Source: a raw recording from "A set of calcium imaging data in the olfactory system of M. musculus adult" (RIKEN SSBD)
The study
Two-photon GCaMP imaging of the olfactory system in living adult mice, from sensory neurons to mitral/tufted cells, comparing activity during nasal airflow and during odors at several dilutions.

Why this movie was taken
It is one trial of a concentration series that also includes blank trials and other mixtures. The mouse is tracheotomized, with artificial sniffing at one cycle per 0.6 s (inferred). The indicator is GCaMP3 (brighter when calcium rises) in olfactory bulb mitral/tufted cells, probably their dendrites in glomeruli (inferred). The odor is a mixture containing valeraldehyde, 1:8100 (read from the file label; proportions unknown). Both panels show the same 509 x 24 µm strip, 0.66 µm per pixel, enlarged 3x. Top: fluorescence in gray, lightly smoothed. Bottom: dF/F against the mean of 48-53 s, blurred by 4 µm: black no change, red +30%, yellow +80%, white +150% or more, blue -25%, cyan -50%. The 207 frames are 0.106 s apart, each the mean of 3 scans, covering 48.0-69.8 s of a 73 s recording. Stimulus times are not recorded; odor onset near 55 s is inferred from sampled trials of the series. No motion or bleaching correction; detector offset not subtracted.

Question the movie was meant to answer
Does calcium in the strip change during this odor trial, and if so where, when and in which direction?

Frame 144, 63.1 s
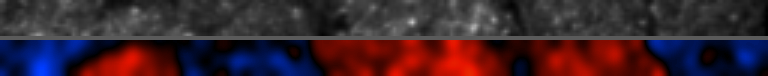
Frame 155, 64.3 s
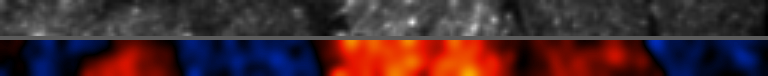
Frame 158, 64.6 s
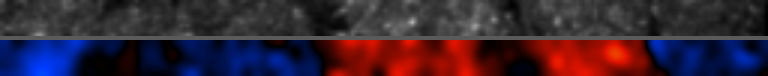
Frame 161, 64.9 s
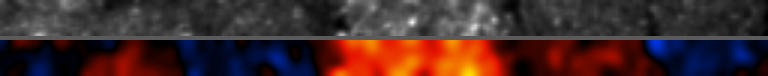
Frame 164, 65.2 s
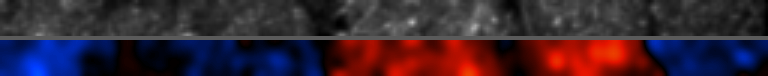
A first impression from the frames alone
A second, waxing and waning response in only one of the odor-driven zones. Seen: the first zone is back near baseline from about 62.1 to 62.9 s. It then pulses with every sniff, with crests of about 18, 36, 37, 42, 41, 41 and 46% by 66.7 s, fading to about 31% by 69.7 s. The neighbour was co-activated and peaked just as high during the odor, yet it stays about 4-8% low and nearly flat, as does the opposite end. The notes report no comparable late rise in the blank trial, suppression then rebound at 1:300, and little recovery at 1:100. Inference: a decaying odor tail may be probing sensory neurons as they recover. Recovery from desensitization, depolarization block or presynaptic inhibition would raise the response while falling residual odor lowers it, giving a peak seconds after offset. Only a sensitive glomerulus would still see the tail, which would explain the selectivity. Release from inhibition, or altered airflow drive, remains possible.

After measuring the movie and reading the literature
A sniff-locked rebound seconds after odor ends
In one trial, about two seconds after a faint odor stopped driving it, one smell-processing zone of a mouse's brain began pulsing again with each sniff, grew stronger for about four seconds and then weakened, with pulses timed like its responses to plain air rather than to the odor.

What could not be tested comes first: odor at the nostril, airflow off, sensory terminals, and a repeat at this dilution. The late response is seen; its cause is not.

In the one 1:8100 trial the first-responding zone (A) and its neighbour (B) are both strongly driven, and both are back near baseline by 62.3 s. B stays 4-6% below its pre-odor level. A is quiet for under a second, then pulses with every sniff, peaking near 67 s and fading to about 22%. All 7 sub-blocks of A rise. The blank drifts only to about 6%. Of three zones strongly driven during odor, only A does this; zones C and D, not driven during odor, rise modestly afterwards.

At 1:300 zone A fires briefly, falls below baseline while odor continues, and rebounds to about 82%. At 1:100 recovery is about 10%, and after benzaldehyde 1:100 there is none. B, flat after 1:8100, is active late in the 3 other odor movies. A fading odor tail meeting recovering sensory input fits this best, but is inferred.

The nearest known result, opened here, is Conway et al. (PMC11633753): the most sensitive glomerulus goes silent in strong odor and rebounds after it, modelled as depolarization block in sensory neurons. That fits 1:300 closely. At 1:8100 zone A was not silenced, yet it went quiet afterwards and peaked later than at 1:300.

What is left as new is sniff timing. Relative to its pre-odor phase, A is 70-81 degrees early in 6 of 6 windows during odor, but within 5 degrees in 10 of 10 late windows, at about 4.5 times pre-odor amplitude. The gray panel agrees. Against a general rule: neither of the other two late rises in A shares this phase. At 1:300 it slides from -73 to -25 degrees as it fades; at 1:100 a small late response stays about 90-110 degrees early. And phase does not identify the cause, because pulse duration and indicator decay alone can shift it as much.

Could processing have made it? Averaging three scans costs about 5% of sniff amplitude and no phase shift. Uncorrected motion is at most 0.14 um. Bleaching would lower, not raise, the signal. The unsubtracted offset and blur change size and edges, not timing. The 48-69.8 s excerpt hides how the response ends, and stimulus times are inferred. There is one mouse, one trial per dilution and possible carry-over. The source paper could not be read.

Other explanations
1. Enhanced airflow response, without residual odor acting as a stimulus (about 25%). Test it needs: airflow stopped or odor verified absent; cannot be run. For: late phase equals airflow phase in 10 of 10 windows; airflow-driven zone Z recovers over the same seconds. Against: A exceeds its pre-odor amplitude about 4.5-fold while Z only regains its own (8.5 against 8.9) and B and E fall below theirs (1.2 against 3.0; 2.0 against 3.9); 0 of 2 other late rises in A has this phase.
2. Same phase by coincidence: a weak odor response that is about 0.12 s later, or longer, than the odor-period one. This is a form of the residual-odor account. A simulation shows that pulse duration and indicator decay alone move the fitted phase over -28 to +65 deg, so phase does not identify airflow as the cause.
3. Release from bulb inhibition or circuit rebound (about 10%). For: a quiet gap, Z at -28% then recovering, D rising as others fall. Against: B, equally driven, does not rebound; more than 6 s of sniff-locked activity needs continuing input.
4. Carry-over from earlier strong trials, or one component clearing slowly, as sole cause (about 8%). For: file numbers suggest that 1:100 and 1:300 came first. Against: A's pre-odor sniff amplitude is ordinary. Untestable here.
5. Motion, bleaching, projection or display artefact (under 2%): see checks.

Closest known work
Nearest: PMC11633753 (Conway et al. 2024; opened). Same: the most sensitive ('primary') glomerulus has sustained responses at weak odor, and at strong odor a rapid fall below baseline and a delayed rebound after odor ends, with delay increasing with strength; M/T dendrites and somata; the adaptation is also in nerve terminals and persists with GABA-B/D2 receptors blocked; modelled as depolarization block. This fits the 1:300 trial closely. Left as new: a late rise after a sustained response at 1:8100, peaking later (67.05 s) than at 1:300 (64.6 s), and its airflow-like phase; no airflow-phase comparison was in the passages read.
PMC11908152 (opened at passages): non-monotonic M/T glomeruli, more so if sensitive, modelled by inhibition; no post-odor rebound in those passages.
PMC3578271 (opened at passages): OFF responses, but in juxtaglomerular neurons.
PMC6397952 (opened at passages): M/T cells signalling concentration decreases on the single-sniff scale.
PMC8059884 (opened at passages): glutamate input sometimes returns slowly after odor; no second rise in the passages read.
PMC4585128 (opened at passages): minutes-long peripheral habituation.
PMC7335155 (opened): sensory-neuron antagonism; the search terms gave no rebound.

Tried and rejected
A free sniff period per movie gave 0.597-0.613 s, biased by phase shifts; replaced by the pre-odor period (0.5965-0.599 s) and the A-minus-E difference. Motion, saturation and repeated frames rejected as causes. 'Selective to one zone in general' rejected: B has late responses in 3 of 3 other odor movies. 'Stronger odor always delays the rebound' rejected here: half-rise is 63.45 s at 1:8100, 62.92 s at 1:300 and 64.09 s at 1:100. 'Small late responses have airflow timing' rejected by 1:100. 'Phase proves airflow drive' rejected by simulation. A-minus-E is a weaker reference outside 1:8100, because E itself responds late there; its pre-odor value also varies by movie, 53-81 deg. A check stopped with an error after one line and was rerun as a check.

